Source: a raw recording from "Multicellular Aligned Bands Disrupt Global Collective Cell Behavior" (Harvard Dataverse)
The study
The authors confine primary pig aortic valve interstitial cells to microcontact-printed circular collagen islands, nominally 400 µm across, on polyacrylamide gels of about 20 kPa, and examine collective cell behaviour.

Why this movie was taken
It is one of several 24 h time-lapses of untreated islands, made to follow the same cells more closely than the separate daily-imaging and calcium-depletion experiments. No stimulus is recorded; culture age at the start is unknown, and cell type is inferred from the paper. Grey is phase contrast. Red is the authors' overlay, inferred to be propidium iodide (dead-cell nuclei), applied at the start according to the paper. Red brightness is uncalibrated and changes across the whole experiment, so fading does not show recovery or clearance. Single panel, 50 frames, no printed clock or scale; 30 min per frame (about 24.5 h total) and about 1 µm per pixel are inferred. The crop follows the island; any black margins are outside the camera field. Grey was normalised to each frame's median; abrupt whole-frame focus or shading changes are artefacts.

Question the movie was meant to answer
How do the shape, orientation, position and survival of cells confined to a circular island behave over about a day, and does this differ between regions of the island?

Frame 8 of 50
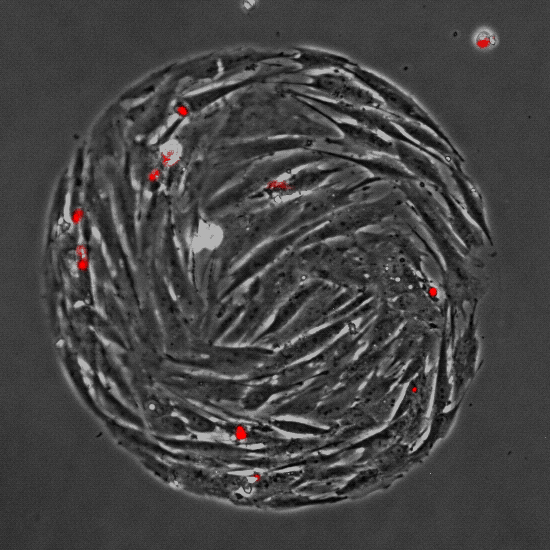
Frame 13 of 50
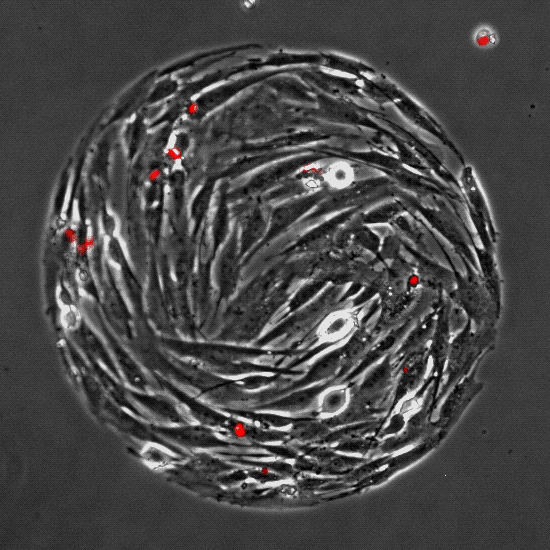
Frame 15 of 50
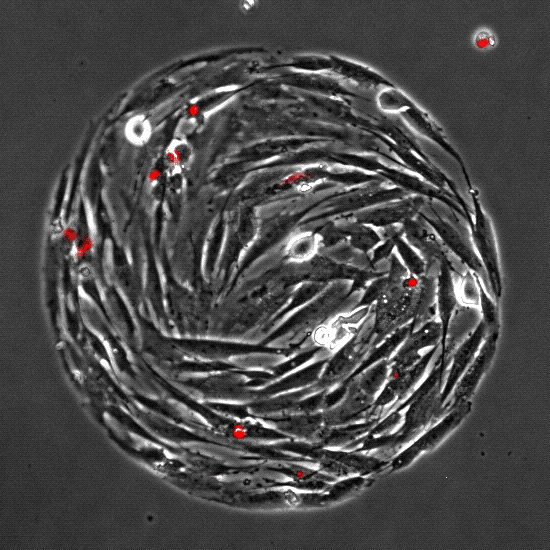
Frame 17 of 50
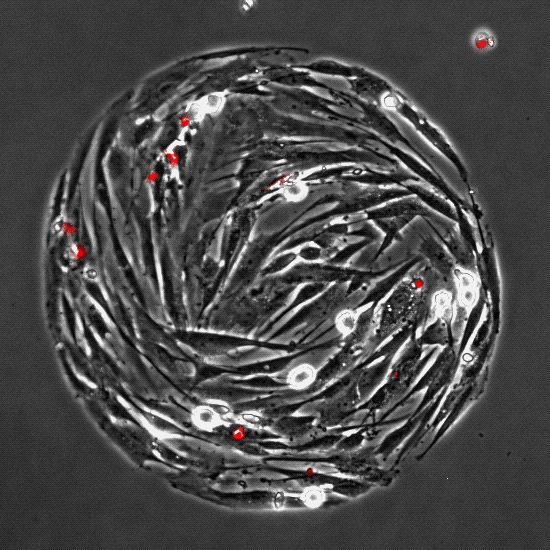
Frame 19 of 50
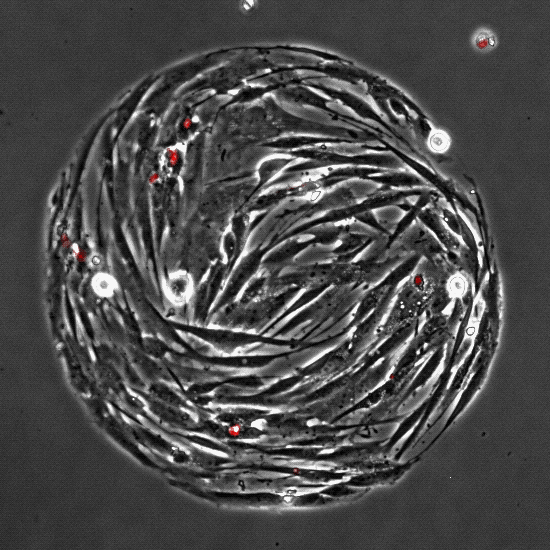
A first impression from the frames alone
A refractile dead-cell fragment seems to ride the cell lane into the right-hand bend and turn around it. Seen: a small angular bright body lies beside the smeared dead nucleus above centre in frames 8 to 19. What looks like the same body advances along the cells' long axes in frames 20, 21, 22, 23, 24 and 26, covering very roughly a quarter of the island's diameter, mostly in one direction (clockwise). In frames 31 to 41 it sits at the right-hand bend. By frames 44 to 50 a similar body lies inside the bend, on the inward fan. Inference: the notes describe local back-and-forth sliding, but this path looks like persistent transport along a lane followed by passage around an orientation defect. It also exceeds the modest clockwise drift estimated for the sheet. Rolling on the cell surface or a swap between similar particles (gaps at frames 26 to 29 and 41 to 44) could also explain it.

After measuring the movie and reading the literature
Dead-cell debris shifts along cell lanes
One small bright particle that starts stuck to a dead cell moved to and fro along the lanes of a crowded island of valve cells, then about a fifth of the way across it in one run, and drifted past a hairpin bend in the lanes, but whether the cells carried it could not be shown.

The test this claim most needs came out against it. If cells carry the particle, cells near it should shift when it does. My first measurement said so (rho 0.69), but its windows included the attached corpse. With windows at least 45 px away, the correlation over frames 1-25 is 0.37, below the best shifted control (0.44); step signs agree in 14 of 21 cases, no more than on the opposite side of the island. Frames 8-25 alone give 0.54 (p 0.07). Carriage by the neighbouring stream is therefore not shown; carriage by one host cell is untested, as no host cell was segmented.

What remains is a track, n of 1. A hard-edged bright body, stuck to a propidium iodide-positive corpse from frame 1, can be followed by hand to frame 42 apart from frame 17, where a rounded cell hides it. Frame 43 is a dim streak, so the inner-fan leg is probable only. Over frames 1-25 it travels 264 px for a net 138, mostly along the local cell axis (10 degrees), with reversals. Only frames 17-25 are one-way, 92 px in about 4 h. Sheet drift is much too small (0.8 px per frame), but over frames 1-19 its net 69 px is not far above the 61 px of the most mobile of seven other remnants.

From frame 25 it stops advancing and drifts inward across the lanes. A +1/2 defect lies near (405,243), and the body passes within the resolution of that measurement at frames 38-42. Passage is seen; steering is not tested.

Could processing have made this? Positions are hand-placed, and half-hour frames leave steps unseen. Two-dimensional phase contrast cannot separate inside, on top and between cells. Orientation smoothing (16 px, three frames) blurs the core's position. Saturation outlines the body but does not move it. None would create a 138 px track.

Elsewhere, none of six linked remnants in islands 5-1 and 4-2 made such a journey; two of four in 5-1 moved to and fro. Island 10-2 was not trackable.

The source paper could not be opened; the record is silent. Fibroblasts sliding along their axis and flipping polarity are known (PMC10372565), as is uptake of dead neighbours (PMC6695441). What is left as new is one debris track, most simply cargo on or in one sliding cell (0.5), with rolling or squeezing between cells a serious rival (0.35). Beads on and inside labelled cells, followed through many bends, would decide.

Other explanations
1. Rolling or being squeezed on or between cells, with lanes acting only as grooves (0.35). For: outline alternates between polygon and thin rod (f26, f31, f41-43); crosses lanes f26-33; fast run has little matching flow (23 of 88 px). Against: it stays beside corpse material to about f29 by eye. A flake inside a cell could also turn.
2. Swap of similar particles (under 0.1 for f18-42; about 0.25 at f42-44). For: 22-23 px steps, dim f43, similar particle nearby f45-50. Against: one angular body in every frame f18-42; no second candidate seen at f43.
3. Stage drift or sheet rotation (under 0.03): outside markers and island centre shift about 6 px; mean flow 0.8 px/frame.
4. Steering by the defect (about 0.03): one passage cannot show it; bend present before arrival.
5. Identity as crystal or dust rather than cell fragment (about 0.35, separate from cause): rigid angular shape for a day; not itself PI-positive.

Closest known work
Nearest: PMC10372565 (opened), fibroblast monolayers on ridges with +1/-1 defects; fibroblasts move along their long axis and flip polarity (about 2.5 h in the model), without large-scale collective migration. Same: spindle cells, to-and-fro along the axis, defects. Differs: no debris followed, imposed integer defects. Left as new: one described debris track in a valve-cell island.
PMC6695441 (opened): non-professional phagocytosis in 21 normal cell lines including fibroblasts. Same: dead cells taken up by neighbours. Differs: no transport tracking.
PMC5691206 (opened): spreading sarcoma sheets take up or adsorb microparticles. Differs: synthetic small particles, no defects.
PMC6364505 (opened): amoebae carry microcargo. Differs: Dictyostelium, added cargo.
PMC10019763 (abstract only): +1/2 defects self-propel in myoblast sheets.

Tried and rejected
Near-window flow correlation (rho 0.69; 0.57 with smaller windows): rejected as evidence of carriage because the windows include corpse or body. Advected tracers started at the body (106 of 138 px from f1, 64 of 109 from f8, 37 of 92 from f17): grid windows can include the body. On-lane strip (r 0.88): contains the body. Strips 13 px to either side: uncorrelated (-0.08, 0.03), some hits at the search limit. Masked granules: jumps, inconclusive; strip below r 0.20. During f25-42 near-window rho 0.71 was exceeded by a shifted control (0.81). Outside-particle template tracking failed and centroid tracking had single-frame jumps; sampled positions were steady. Red disappears in the whole movie at f21-25; 2-5 red pixels 18-33 px away at f33-37 are too faint to use. Wholesale particle swap rejected for f18-42 only.

